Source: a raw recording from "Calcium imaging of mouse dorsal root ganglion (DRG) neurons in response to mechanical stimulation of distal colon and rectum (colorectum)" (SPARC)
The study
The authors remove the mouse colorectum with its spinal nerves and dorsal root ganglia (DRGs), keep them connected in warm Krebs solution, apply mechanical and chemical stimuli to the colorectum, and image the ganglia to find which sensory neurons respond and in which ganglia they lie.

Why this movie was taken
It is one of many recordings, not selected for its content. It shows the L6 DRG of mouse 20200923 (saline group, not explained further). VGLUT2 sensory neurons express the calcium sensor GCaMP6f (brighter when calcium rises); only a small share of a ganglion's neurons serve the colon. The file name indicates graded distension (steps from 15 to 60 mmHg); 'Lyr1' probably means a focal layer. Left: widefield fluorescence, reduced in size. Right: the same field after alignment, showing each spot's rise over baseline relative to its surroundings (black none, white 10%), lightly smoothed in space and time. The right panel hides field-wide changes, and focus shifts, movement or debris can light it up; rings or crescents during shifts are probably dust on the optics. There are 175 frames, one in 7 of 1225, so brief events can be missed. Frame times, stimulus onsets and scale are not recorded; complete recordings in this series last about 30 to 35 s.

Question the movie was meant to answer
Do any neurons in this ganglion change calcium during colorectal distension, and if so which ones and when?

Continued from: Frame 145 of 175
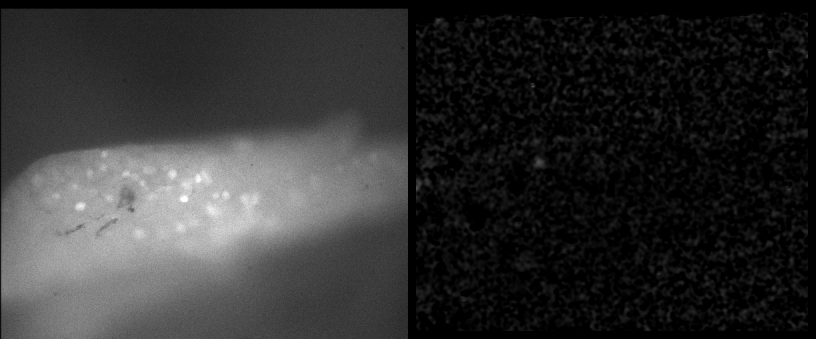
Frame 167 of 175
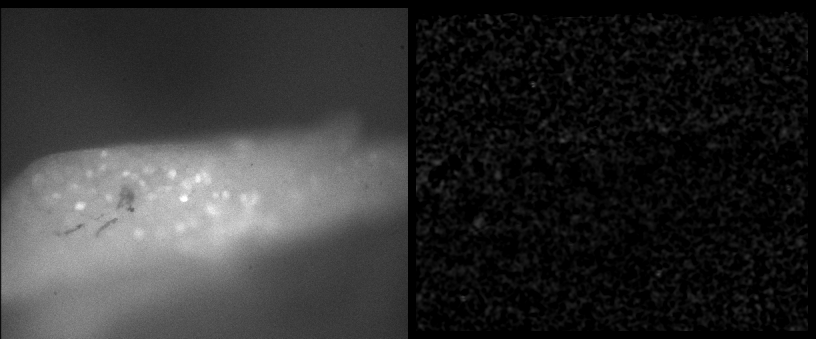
The responding neurons have now largely gone quiet. The faint soma between the central dark patch and the margin dims first and is lost in noise over about 2 s, if the recording has the usual length. That gradual end suits sparse firing that tapers off and calcium that is then cleared. The three neurons near the rounded end show no new burst during the roughly 4 s interval. Resting somas remain distinct in the raw fluorescence, so gross loss of focus is unlikely to hide another strong response. The ganglion holds still near its resting position, with none of the tugs that preceded the four bursts, so the distension series has probably ended.

Late on, a compact glow returns beside the streaks and is still there, dimmer, at the end. The deeper soma is probably firing weakly again. The raw fluorescence rises there too, and the ganglion does not move, so a new pressure step cannot explain it; a late relaxation of the wall or spontaneous activity could. A fainter speck between the rounded end and the dark patch appears only at the end and barely exceeds noise, so it is not evidence of renewed firing.

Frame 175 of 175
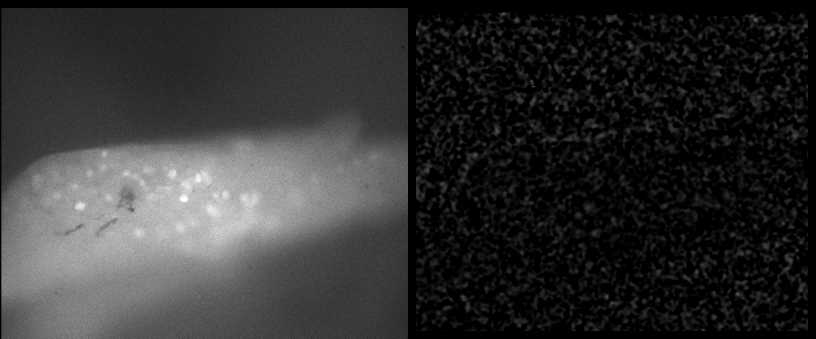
The sensory neurons are quiet at the end of the recording. The glow beside the streaks falls to noise within about a second, if the recording has the usual length, as calcium would after a short weak bout, and the speck between the rounded end and the dark patch is lost sooner. Only the ganglion margin brightens slightly, as a thin line with no matching soma, so this is a small drift rather than firing.

The three neurons near the rounded end have now been silent for about 7 to 8 s, longer than any gap between their four episodes, and the ganglion has stayed near its resting position. This fits an ended distension series, although lasting adaptation could add to it. The movie therefore supports those three and the neuron on the dark patch's flank as responders, with different firing patterns, and makes a deeper soma by the streaks probable. The faint soma between the dark patch and the margin, active mainly after the last stretch, is less certain. Each burst followed a tug on the ganglion, which ties the firing to a mechanical stimulus; exact pressures still need the stimulus record.

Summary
Stretch-sensitive endings in the gut wall send spikes to cell bodies in the ganglion, where calcium entry brightens GCaMP6f and pumps then clear it. Times assume a 30–35 s recording.

The ganglion was quiet for about 1.5 s. It was then displaced four times, each time farther, near frames 7, 40, 73 and 105. Each displacement lasted about 24 frames (4–5 s) with 8–9 frames between, and each was followed within about three frames by firing. In the first episode the strongest response came from a neuron at the rounded end's margin, which fired tonically. In later episodes it gave only bursts, while the cell nearest the rounded end became the main, sustained responder. A third soma, toward the dark patch, fired briefly in episodes one, two and four and most strongly in three. A fourth, on the dark patch's flank, responded most at the first step and faded over the series. A different, faint soma between the dark patch and the margin was active mainly around and after the last release (about frames 120–155), and the deeper glow by the streaks returned briefly near frame 165. All were quiet by the end.

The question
Yes for which neurons and when; not for exact pressures. Three somas near the rounded end and one on the dark patch's flank clearly change calcium. A deeper soma by the streaks probably does too: it brightens in all four episodes, and recordings of this ganglion labelled as other focal layers (Lyr2, Lyr3) show a sharp, step-locked soma there. Most visible neurons never respond. Calcium onsets fall near frames 9–10, 41–42, 74–75 and 106–107.

The displacement acts as an unplanned stimulus mark. Lyr2, Lyr3 and an L5 recording from another mouse shift at the same frames, whereas a shear recording does not show the four steps. An earlier study of this preparation used 15, 30, 45 and 60 mmHg steps of 5 s (PMC6513768), so the four displacements are probably those steps. Movement alone does not explain the signals, because they are compact, differ between neighbours, and decay or rebound while the ganglion is held still.

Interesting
1. Firing did not simply grow with pressure. The strongest first-step neuron, the flank neuron and the deep soma responded less to later steps. The main neuron was nearly silent at step one here but fired strongly at it in Lyr2, so this recording alone cannot give it a fixed threshold. I am confident of the pattern; adaptation, earlier stretches or local wall mechanics could cause it. Steps in random order with long rests would separate these.

2. Neighbouring neurons peaked at different times under a held load (frames 116–130), and two brightened as the ganglion moved back at frames 97–100. In Lyr2 the same two cells also brighten near that release and after the last one, so some endings may discharge on unloading. Separate receptive fields or adaptation could explain the asynchrony. Contractions are less likely if the bath contained nifedipine, as in the earlier study (PMC6513768). Releasing pressure slowly or fast, and probing the gut wall locally, would test this.

3. The faint soma fired weakly for about 4–5 s after the last release, and the deep soma for about 2 s later on, without a new displacement. They could sense the relaxing wall or fire spontaneously. Confidence is low to moderate, because the signals are small and the faint soma's late bout is not seen in Lyr2 or Lyr3. Longer recordings after release, and unstimulated controls, would show whether it recurs.

